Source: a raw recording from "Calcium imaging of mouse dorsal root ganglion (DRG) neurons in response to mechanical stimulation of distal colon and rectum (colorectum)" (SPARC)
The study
The authors image dorsal root ganglia (DRG) still connected to the mouse colorectum ex vivo, to characterise how colorectal sensory neurons respond to mechanical and chemical stimuli and where they lie in thoracolumbar and lumbosacral ganglia.

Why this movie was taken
It is one of many recordings made across ganglia, mice and stimuli, not chosen for what it shows; it may be uneventful. It shows the T13 DRG of mouse 20200110 (male, 14.8 weeks, saline group). The stimulus, inferred from the file name, is probably graded colorectal distension (steps from 15 to 60 mmHg); onset times are not recorded. VGLUT2 sensory neurons express GCaMP6f (brighter when calcium rises); only a small share of a ganglion's neurons serve the colon. Widefield. Top: fluorescence as deposited, reduced in size. Bottom: same field, aligned, each spot's rise over its baseline relative to its surroundings (black none, white 4%), lightly smoothed in space and time; it hides field-wide changes, and movement, focus shifts or debris can light it up; rings or crescents when tissue shifts are probably dust. 175 frames, one in 12 of 2100, about 0.2 s apart, 0 to about 35 s (timed from this mouse's other recordings); brief events can be missed. Scale not recorded.

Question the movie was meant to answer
Do any neurons in this ganglion change their calcium signal during the recording, and if so which, when and for how long?

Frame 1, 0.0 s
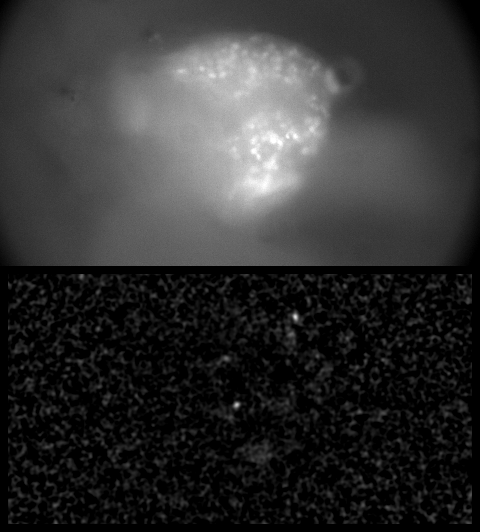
The thoracolumbar T13 ganglion houses the cell bodies of sensory neurons, each wrapped by satellite glia and sending one branch to the periphery and one to the spinal cord. Some of these neurons innervate the colorectum. When stretch opens mechanosensitive channels in their endings, spikes travel toward the cord and can also invade the soma, where voltage-gated channels admit calcium and GCaMP6f brightens. In lumbosacral ganglia from the same reporter cross, one spike can lift the signal by more than 3%, it settles within 1 to 2 s, and spikes faster than about 0.5 Hz sum (PMC6513768). In this thinned, smoothed version it therefore shows brief bursts as flickers and sustained firing as a plateau. The experiment probably asks which neurons are recruited as distension grows.

VGLUT2-lineage somata are packed along one rim of the ganglion and in a second cluster near its tapering end; the dimmer, hazy areas probably include axon bundles and cells out of focus. Steady brightness reflects reporter level and depth as well as calcium, so the brightest cells need not be active.

Most of the ganglion is quiet, but two soma-sized spots stand above their own baselines, one in the rim population and one at the edge of the second cluster, with a fainter third at the inner margin of the rim population. They may be neurons with calcium already raised, from spontaneous firing or an earlier stimulus; a single frame cannot exclude slight focus change or bleaching, nor link them to the colon.

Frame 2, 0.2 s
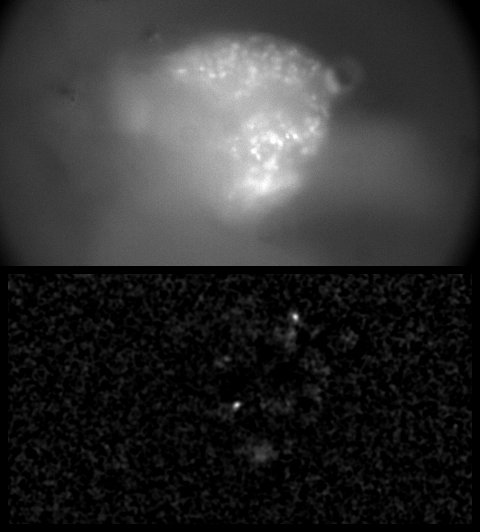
The ganglion is essentially unchanged over this fifth of a second, and no further neuron has clearly joined. The same two soma-sized spots, one in the rim population and one at the edge of the second cluster, stay raised at the same positions and about the same strength, while the random speckle around them reshuffles and weakens. That makes camera noise an unlikely source, although smoothing in time ties neighbouring frames together. If they are neurons, steady calcium is expected on this timescale: in other preparations GCaMP6f and somatic calcium clearance take several tenths of a second or longer to decay, so the cells could be firing still or just have stopped.

The faint third spot is no stronger. A hazy patch over the tapering end stands out slightly more, but it is broader than one soma and blurred, so it probably reflects out-of-focus tissue or a small focus change rather than an identifiable responding cell.

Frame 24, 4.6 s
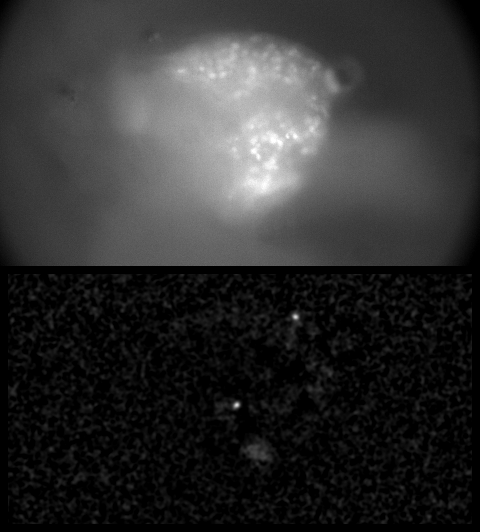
The two candidate neurons, one in the rim population and one at the edge of the second cluster, hold their signal for more than four seconds with no clear decline. This makes it unlikely that they had only just stopped firing: in DRG somata, GCaMP6f usually returns to baseline within 1 to 2 s (PMC6513768). If calcium is truly raised, ongoing or repeated firing is probably sustaining it, balanced by pumping and uptake into stores. A slow drift in focus or bleaching could also keep a spot above its baseline, and only a later fall or fresh rise would separate these.

The faint third spot, at the inner margin of the rim population, behaves differently. It is up at the start, peaks again near 1.0 s, is gone by about 2 s and returns briefly near 3.2 s. Each flicker is compact, sits at the same place and lasts about a second, which suits one or a few spikes followed by clearance, so this is probably a third neuron firing in short bursts. The broad haze over the tapering end strengthens to about 2.6 s and then starts to fade, consistent with slow change in bright, out-of-focus tissue. Nothing here marks a stimulus onset.

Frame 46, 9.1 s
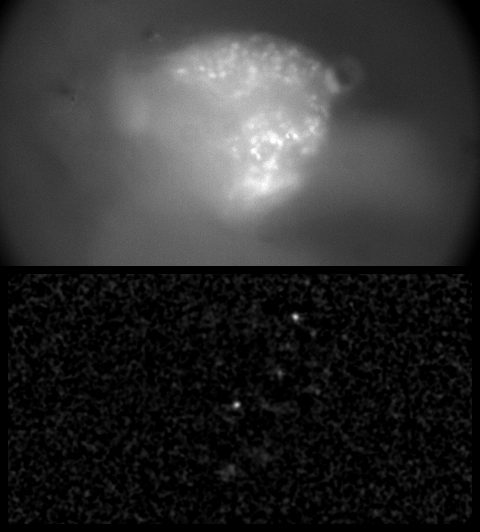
The ganglion still shows the same two candidate neurons, now raised for about nine seconds and weakened by only about 15% by the end. If this is calcium, such a plateau favours sustained or repeated firing over the tail of one brief burst, though slow drift or bleaching remains possible. The faint neuron at the inner margin of the rim population flickers again, peaking near 6.2 s and gone by about 7 s, as expected from another short burst.

A different weak, soma-sized spot emerges from about 5 to 7 s between the rim population and the second cluster, well away from that neuron, and stays in place to 9.1 s. Its persistence argues against pure noise. A build-up over two seconds and a plateau would suit slow, repeated spikes in one neuron, perhaps one below focus. Its timing cannot be tied to distension.

The haze over the tapering end goes on fading while a faint patch appears beside it, which fits a small tissue or focus shift better than neurons switching off. The remaining neurons show no clear recruitment.

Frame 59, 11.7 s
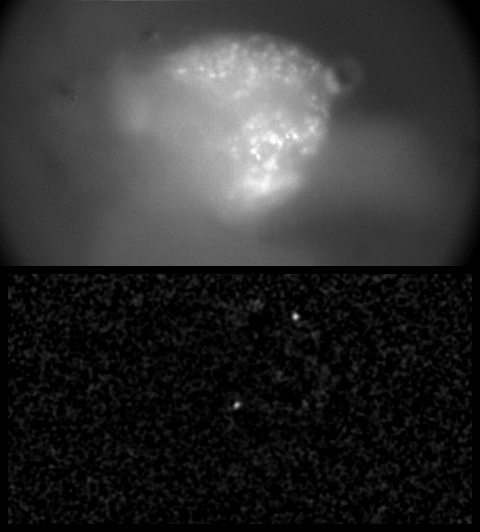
The weak candidate between the rim population and the second cluster is going quiet gradually. It holds until about 10 s, then declines in steps and is at roughly half its plateau by 11.7 s, still just visible. Its signal has therefore lasted more than six seconds, too long for one brief burst if calcium clears as in other DRG somata, so slowing low-rate firing is a reasonable explanation. The haze at the tapering end had mostly faded before this decline began, so a tissue shift affecting both is not needed to explain it, although so small a rise from a cell probably out of focus remains only a weak response.

The two stronger candidates stay raised, now for nearly twelve seconds, the one in the rim population almost unchanged and the one at the edge of the second cluster about a fifth below its early level. Sustained firing remains plausible, though slow drift or bleaching is not excluded. The faint neuron at the inner margin of the rim flickers near 9.4 and 10.7 s, again too briefly for more than short bursts. A diffuse, very faint patch in the outer rim population at 11.3 to 11.7 s is not a distinct soma, and no other neuron is clearly recruited.

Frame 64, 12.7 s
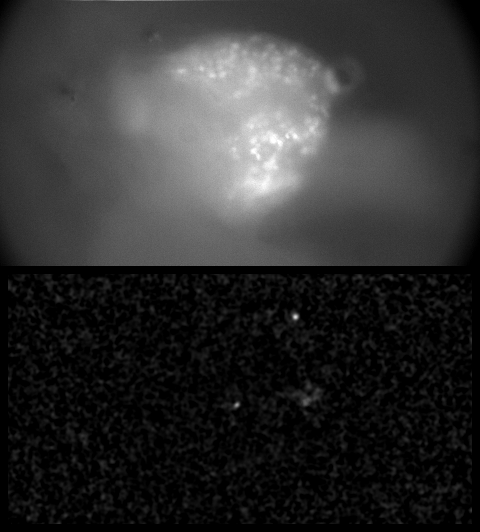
Something new is starting in the outer part of the second cluster, close to the ganglion's edge. One soma-sized spot there, barely above background at 11.7 s, strengthens slowly, and by 12.7 s it sits within an irregular patch wider than a single cell body. Several neighbouring neurons may be admitting calcium together, or one deeper neuron may be blurring across them. Yet the rise is weak, has no sharp soma outline, and builds over about a second, so bright, densely packed somata shifting slightly in position or focus could produce it too. Persistence in separate, cell-shaped spots would favour firing; collapse of the whole patch at once would favour movement.

The rim candidate stays steadily raised, whereas the one at the inner edge of the second cluster loses about a quarter of its signal within this second and is now well below its level in the first seconds. That divergence suggests its firing is easing, and it argues against one drift shared by both. The neuron at the inner margin of the rim gives another brief flicker near 12 s. Nothing yet ties the new patch to distension.

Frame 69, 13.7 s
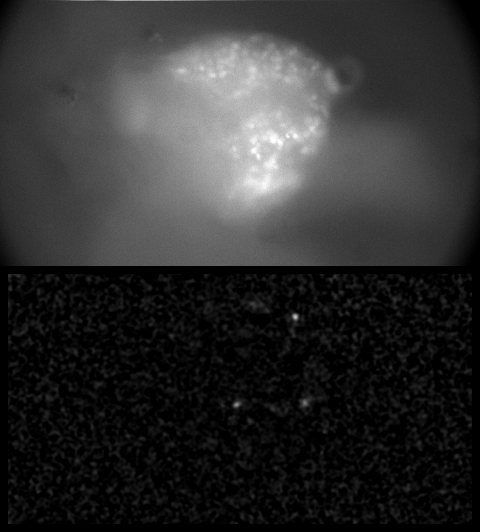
The patch in the outer second cluster was mostly tissue movement, but it leaves behind one soma-sized spot that may be a newly active neuron. The patch peaks at 12.9 s, just as a diffuse patch flashes in the distant rim population and the whole ganglion shifts slightly, and nearly all of it is gone by 13.3 s. In other preparations, somatic GCaMP6f signals seldom fall that fast, and neurons so far apart would hardly start and stop together, so a brief shift, perhaps from tissue being tugged, fits better than several neurons firing.

The remaining spot is where the signal first strengthened before the patch spread and before the ganglion moved, and it stays compact and moderately raised to 13.7 s. Modest firing could sustain it, although incomplete return of the tissue could too; a faint patch reappearing in the rim population suggests that movement continues.

The two original candidates persist through the disturbance. The inner one pauses in its decline, at about 60% of its level in the first seconds, so its firing has probably slowed without stopping.

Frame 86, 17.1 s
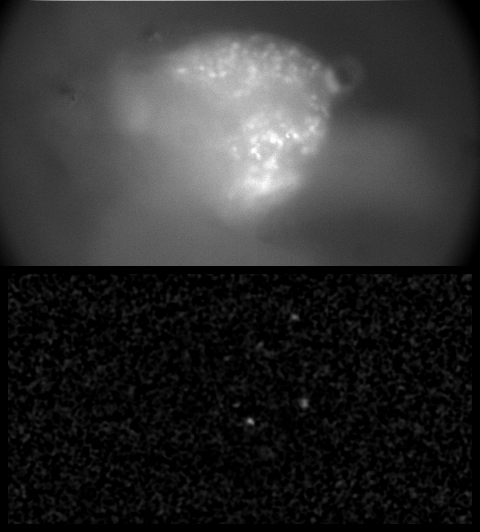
The active set is changing: one neuron is going quiet while another begins to respond. The original candidate at the inner edge of the second cluster resumes its decline from 13.7 s, is at about a third of its early level by 15.5 s and a quarter by 17.1 s. Counting from its first loss near 8 s, this fade is far slower than the 1 to 2 s in which GCaMP6f usually clears from DRG somata (PMC6513768), so firing probably slows gradually instead of stopping at once.

A separate soma-sized spot nearby, deeper in the same cluster toward the tapering end, is faint up to about 14.5 s, dips near 15 s, then climbs from about 16.3 s and is clear by 17.1 s. That compact rise resembles the onset of a spike train after a weak earlier burst. It lies several spot-widths from the fading cell, so simple displacement of that cell is unlikely.

The outer-cluster spot stays raised, now more than three seconds after the disturbance, which strengthens it as a candidate neuron. The rim candidate weakens to about half its early level. These different time courses favour individual activity over one shared movement, though local focus changes remain possible, and distension timing is unknown.

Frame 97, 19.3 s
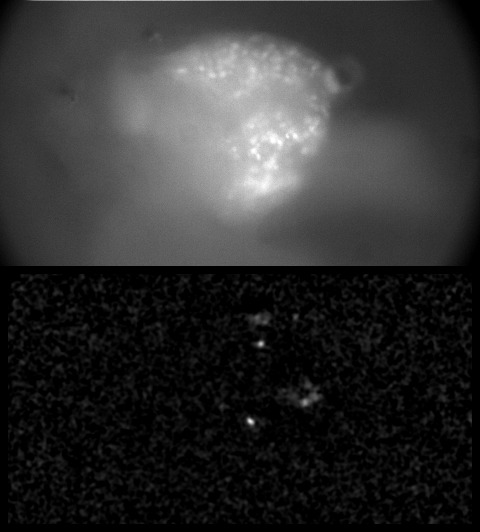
Two neurons now give the most convincing calcium responses so far. The deeper cell in the second cluster keeps brightening after 17.1 s, reaches a plateau by about 17.9 s and holds it to 19.3 s. Another soma-sized spot, on the inner side of the rim population, is only a hint at 17.1 s, clear by 17.5 s and still strengthening to about 19 s. A rise over one to two seconds followed by a plateau suits a spike train in which calcium entry comes to balance clearance. The close onsets could reflect a shared stimulus, but timing alone cannot show this.

Diffuse patches again flash in the rim population, at 17.9 to 18.1 s and 19.3 s, the second time with one around the outer-cluster spot. Their abrupt return, as the ganglion itself shifts, supports repeated tissue movement. Neither strong cell follows the patches as they come and go, so movement explains them poorly. The outer-cluster spot persists, though it dips with the first patch and brightens with the second.

As these cells rise, the two original candidates finish fading: the one at the inner edge of the second cluster reaches background by about 19 s, and the rim candidate drops to about a third of its early level.

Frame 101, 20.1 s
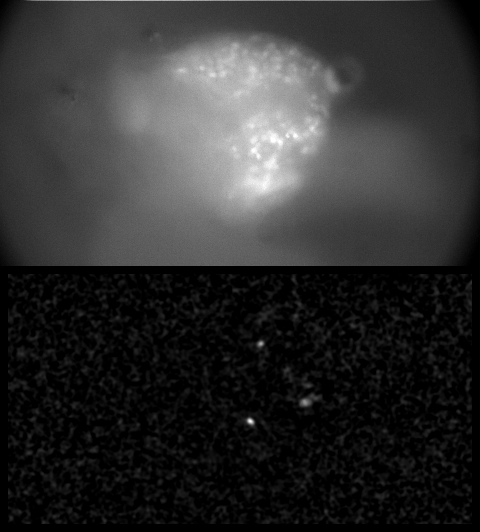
The tissue disturbance settles while the two convincing neurons keep their calcium raised. The deeper cell in the second cluster holds its plateau with no visible decline, now for a little over two seconds, so firing probably continues there and calcium entry still matches clearance. The inner rim cell stays compact but dims slightly by 20.1 s. Its firing may be slowing, although the drop is small and could be a slight focus change.

The diffuse rim patch is almost gone by 19.7 s. The patch around the outer-cluster spot peaks at about 19.5 s and then shrinks more gradually, leaving a soma-sized core with a faint tail. This repeats what happened after 12.9 s: the surroundings collapse while the same spot remains. The spot was also still raised between about 18.2 and 19.1 s, when the ganglion had moved back close to where it lay before the first tug. Lasting displacement therefore explains it poorly, and a neuron with modestly raised calcium is more likely, with movement adding to its brightness during each tug. No other neuron clearly joins.

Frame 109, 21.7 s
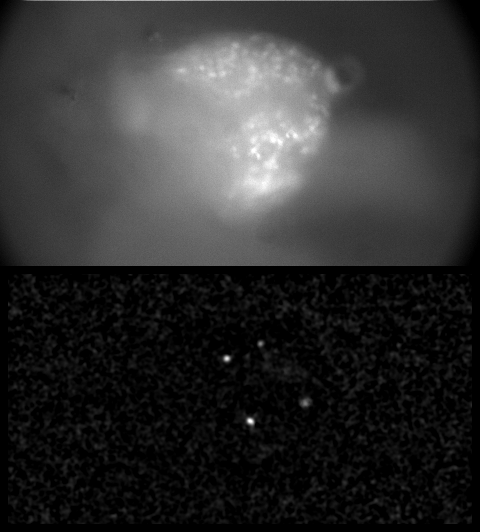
The neuron at the inner margin of the rim population, which until now gave only brief flickers, enters a sustained bout, bringing the convincing calcium responses to three. Its signal lifts off at about 20.1 s, is clear by 20.7 s, then brightens steadily to 21.7 s. Such a compact rise over more than a second fits calcium accumulating during a spike train. The ganglion keeps a steady position during this climb, so movement explains it poorly. It follows the other two strong cells by about three seconds; a higher distension threshold could explain that delay, but this is a guess, and its earlier flickers show that it also fires at other times.

The deeper cell in the second cluster holds its plateau, now for nearly four seconds. The inner rim cell falls to about half its peak by 20.9 s and then stays there instead of vanishing, so firing has probably slowed rather than stopped. The original rim candidate reaches background by about 21.5 s, completing its gradual fade. The outer-cluster spot loses its tail and remains as a dim, rounded core. A faint haze between the populations near 21.5 s is too broad for one soma.

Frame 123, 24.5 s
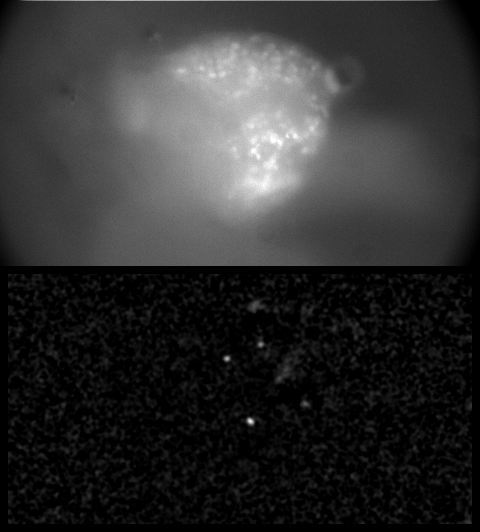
The third neuron, at the inner margin of the rim population, stops its steady climb and stays raised, but unevenly: it peaks near 21.9, 23.1 and 24.2 s, losing about a third of its signal in between, before dimming by 24.5 s. Such waxing and waning fits repeated short bursts that partly sum, as its earlier isolated flickers would if they came closer together. The last drop coincides with renewed tissue disturbance, so a focus change could also contribute to it.

The deeper cell in the second cluster remains the steadiest responder, near its plateau for more than six seconds with only a slight easing after about 23.7 s, which probably requires ongoing spikes. The inner rim cell persists at about half its peak, consistent with slower firing.

Broad, faint patches appear between the populations and in the outer rim at 24.1 to 24.5 s as the ganglion jolts, and their blurred, shifting shapes suggest movement, not recruited neurons. The outer-cluster spot is fairly steady until then and weakens as they strengthen, so movement modulates its brightness. No new neuron is convincingly active.

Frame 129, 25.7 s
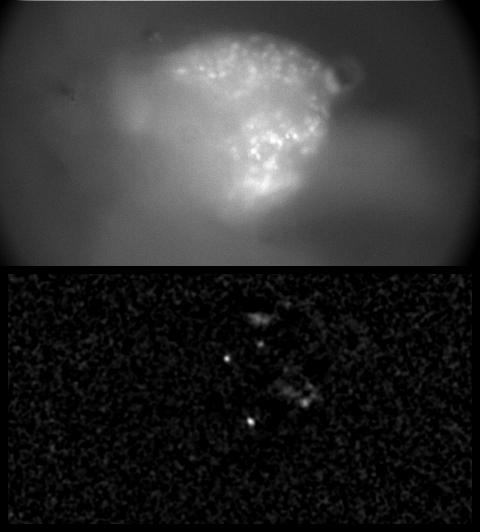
The ganglion appears to be tugged rhythmically, while its convincing neurons keep separate time courses. At 25.7 s diffuse patches return together in the rim population and around the outer-cluster spot, as near 12.9 and 19.3 to 19.5 s. Each time a weaker patch in the outer rim came a little over a second earlier, at about 11.5, 18.0 and 24.5 s. Spacing of about six and a half seconds suggests a recurring mechanical cycle, perhaps pulsing bath flow or gut contractions, though three cycles cannot identify its source.

The deeper cell in the second cluster holds its plateau, now for nearly eight seconds, so sustained firing remains its likeliest explanation. The third neuron, at the inner margin of the rim, regains most of its signal by 25.5 s, so its earlier dimming did not mark the end of firing. The inner rim cell rises almost to its earlier peak around 25.0 s and weakens again by 25.7 s. A few spikes could do this, but it is strongest when the rim patch is absent, so movement may contribute.

The outer-cluster spot strengthens before its surroundings light up. Its brightening again tracks the disturbance, but it has not returned to its early background between tugs, so a weakly active neuron remains likely. No new neuron clearly joins.

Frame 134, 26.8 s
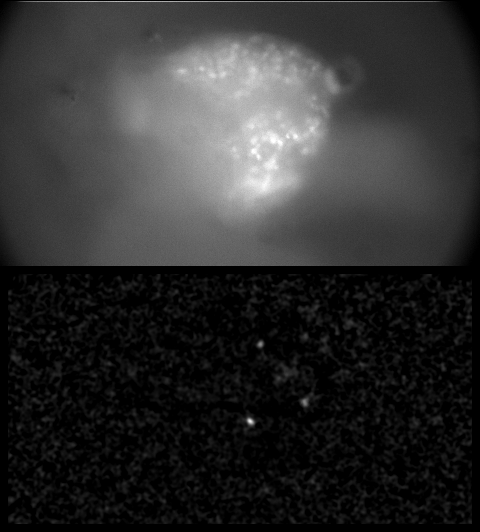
The third neuron, at the inner margin of the rim population, goes quiet after about six seconds of raised calcium. It dims from 25.5 s, is half gone by 26.1 s and is close to background by 26.8 s. A fall over about 1.3 s fits the 1 to 2 s in which GCaMP6f returns to baseline in DRG somata (PMC6513768), so a fairly abrupt end to firing is the likeliest cause. The decline overlaps a tissue tug but goes on smoothly after it, which makes a focus change a poorer explanation.

That tug peaks at 25.9 s, lighting the rim and several outer-cluster somata together, and mostly collapses by 26.4 s. Its timing supports the roughly 6.5-second mechanical cycle. The outer-cluster spot again remains as a compact core.

The inner rim cell strengthens slightly as the nearby rim patch fades and stays visible to 26.8 s. Renewed spikes are possible, but the patch may have masked it, since signal is shown relative to surroundings. The deeper cell keeps its plateau, now for nearly nine seconds, through another tug, so sustained firing remains likeliest.

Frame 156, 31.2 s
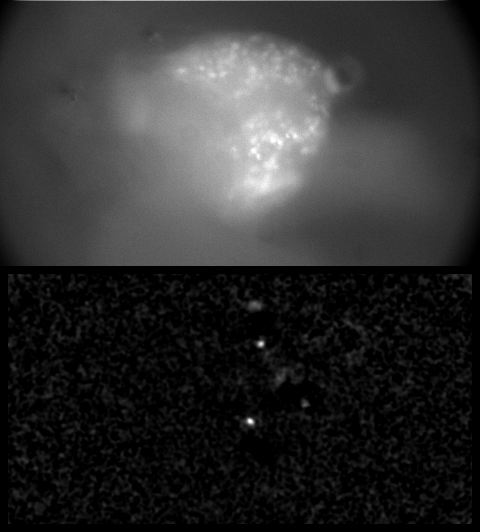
The inner rim cell is probably firing again. It strengthens between 27.4 and 28.6 s, while the tissue is settled, and stays high to 31.2 s with only small fluctuations. Because the rise continues after the nearby patch has gone, a renewed spike train now explains it better than the unmasking I suggested at 26.8 s. If so, this neuron fired, slowed and then fired again over about 14 s. The deeper cell holds its signal for more than 13 s, apart from a shallow dip around 27 to 28.5 s, consistent with sustained firing that briefly eases.

The third neuron does not resume its sustained bout, but flickers briefly near 28.0 and 30.0 s, each time for about a second. These resemble its short bursts before the bout, so it has probably returned to sparse firing instead of falling silent. The original rim candidate also regains part of its lost fluorescence between about 27 and 30.5 s, only faintly above its baseline, which may be slow renewed activity or drift.

The outer-cluster spot stays moderately raised to 30.4 s, then dims as darkening around it and diffuse patches in the rim and between the populations appear at 31.2 s. These resemble the lead-up to the previous tug, about 6.7 s earlier, so movement is likelier than new recruitment.

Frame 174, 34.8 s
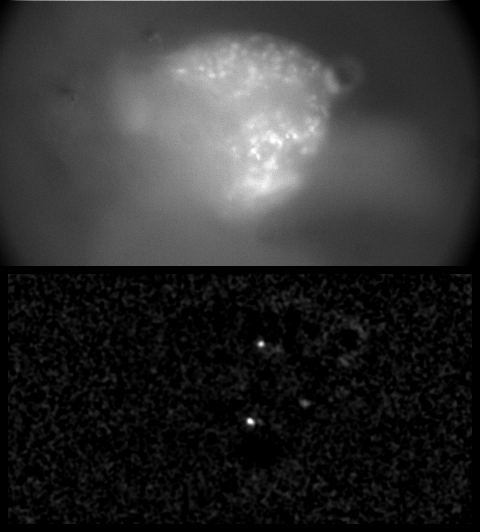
Two neurons end the recording with calcium still raised. The deeper cell in the second cluster stays at its plateau, about 17 s after its onset, and the inner rim cell holds its second rise, now for over six seconds. Ongoing spikes probably sustain both. Colonic afferents in the splanchnic nerve can keep firing through maintained distension after an initial peak (PMC6971316), but in a published protocol with this reporter each pressure step lasts 5 s (PMC6513768). If that holds here, the deeper cell's plateau spans several steps. No stimulus timing links these cells to the gut, and without a final fall, their full duration and a slow drift contribution remain unknown.

The diffuse patches vanish by 31.8 s, and no full tug appears near 32.4 s. The weaker outer-rim phase at 31.2 s did arrive on time, so the mechanical cycle probably continues, with its stronger phase too weak to see. The outer-cluster spot recovers as the patches clear and stays dim but compact to the end. Its persistence without lit surroundings favours a neuron, though a local focus change is possible. The third neuron stays quiet after about 31 s, and no new neuron is recruited.

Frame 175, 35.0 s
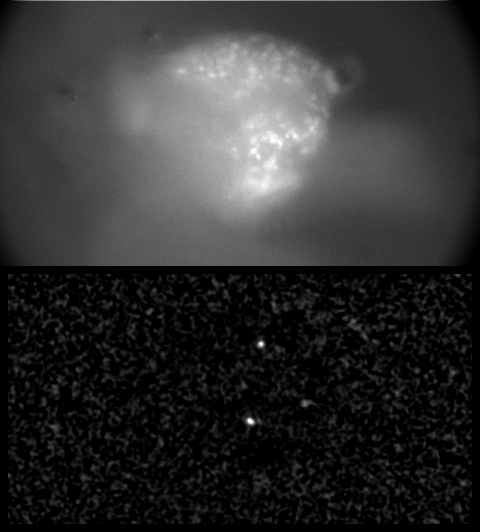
The ganglion does not visibly change in this last fifth of a second. The deeper cell in the second cluster and the inner rim cell keep their calcium raised, and the outer-cluster spot stays dim and compact. Speckle grows across the whole field, including outside the ganglion, so it is noise, probably because smoothing has fewer frames to average at the end, and not new recruitment.

Over the recording, three neurons give convincing responses: the deeper cell from about 16.5 s to the end, the inner rim cell from about 17 s with a half-strength phase between roughly 21 and 27 s, and the third neuron with a six-second bout from about 20.1 to 26.8 s and brief flickers before and after it. Sustained, interrupted and burst-like firing would explain these three patterns. The two spots raised from the start probably belong to neurons whose firing declined slowly, and the outer-cluster spot to one that stayed weakly active from about 13 s; a weak cell between the populations was raised from about 6 to 12 s. So few active cells would suit sparse colonic innervation, but without stimulus times, spontaneous firing is equally possible.

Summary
The T13 ganglion holds sensory neuron somata, some of which innervate the colorectum. When spikes reach a soma, calcium enters through voltage-gated channels and GCaMP6f brightens; extrusion and uptake into stores then lower it, usually within 1 to 2 s in DRG somata (PMC6513768). Most VGLUT2 neurons showed no detectable change. Two candidate neurons, one in the rim population and one at the inner edge of the second cluster, were raised from 0 s. The inner-edge cell faded slowly from about 8 s and reached background by about 19 s; the rim cell faded mainly between 13 and 21.5 s. A deeper cell in the second cluster rose from about 16.3 to 17.9 s and stayed high to 35 s. An inner rim cell rose from about 17 to 19 s, fell to about half between 21 and 27 s, then rose again and held. A third neuron flickered for about a second at a time from 0 s, fired in a sustained bout from about 20.1 to 26.8 s, and flickered again near 28 and 30 s. Sustained, interrupted and burst-like firing would explain these patterns. Diffuse patches, strongest near 12.9, 19.5 and 25.9 s, were probably tissue movement.

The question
The movie answers this partly. Three neurons convincingly change their calcium signal: the deeper cell (about 16.5 s to the end, at least 17 s), the inner rim cell (about 17 s to the end, with a weaker phase) and the third neuron (a bout of over six seconds plus repeated flickers, for example near 1, 3.2, 6.2, 28 and 30 s). The first two are clear at 19.3 and 35.0 s; all three appear at 25.7 s. The two cells raised at 0.0 and 11.7 s probably also changed, by fading at different times while most other somata barely changed, but their onsets were missed. The outer-cluster spot probably marks a weakly active neuron from about 13 s to the end: it brightens further with each tug, yet stays raised when the ganglion is back in place. A weak cell between the populations was raised from about 6 to 12 s. Nothing shows that distension caused any response or that these neurons innervate the colon.

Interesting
1. The active set turns over: two candidates fade between about 8 and 21.5 s, and two other neurons rise between about 16 and 19 s. The fades are much slower than calcium clearance, so firing probably slowed gradually. This could reflect a stimulus change recruiting different afferents, or coincident spontaneous bouts. In a mucosal-shear recording of the same ganglion, the inner-edge cell rises near 17 s and stays up, so slow plateaus are not peculiar to this recording. I am fairly sure of the sequence, but not of its cause. Repeated trials with recorded pressure, compared with unstimulated controls, would test it.

2. The third neuron fires in recurring short bursts. The faint spot at 0.0 s is this cell, and in the shear recording the same soma flickers too, with a longer bout near 9 to 14 s. Spontaneous firing would explain that more simply than distension. I am confident that the flickers are real, not that they are spontaneous. All frames, lidocaine on the nerve, and electrical recording from its axon would help.

3. Tissue movement follows a cycle of about 6.5 s: a weak rim phase near 11.5, 18.0, 24.5 and 31.2 s, and a stronger one after the first three. Similar flashes occur in the shear recording, so the cycle is not specific to distension. Gut contractions or bath flow could tug the ganglion. I am fairly sure of movement and unsure of its source. Filming the gut, stopping flow, or blocking contractions with nifedipine could separate these, though nifedipine also blocks neuronal L-type channels. A calcium-insensitive marker would show whether the outer-cluster spot is real.

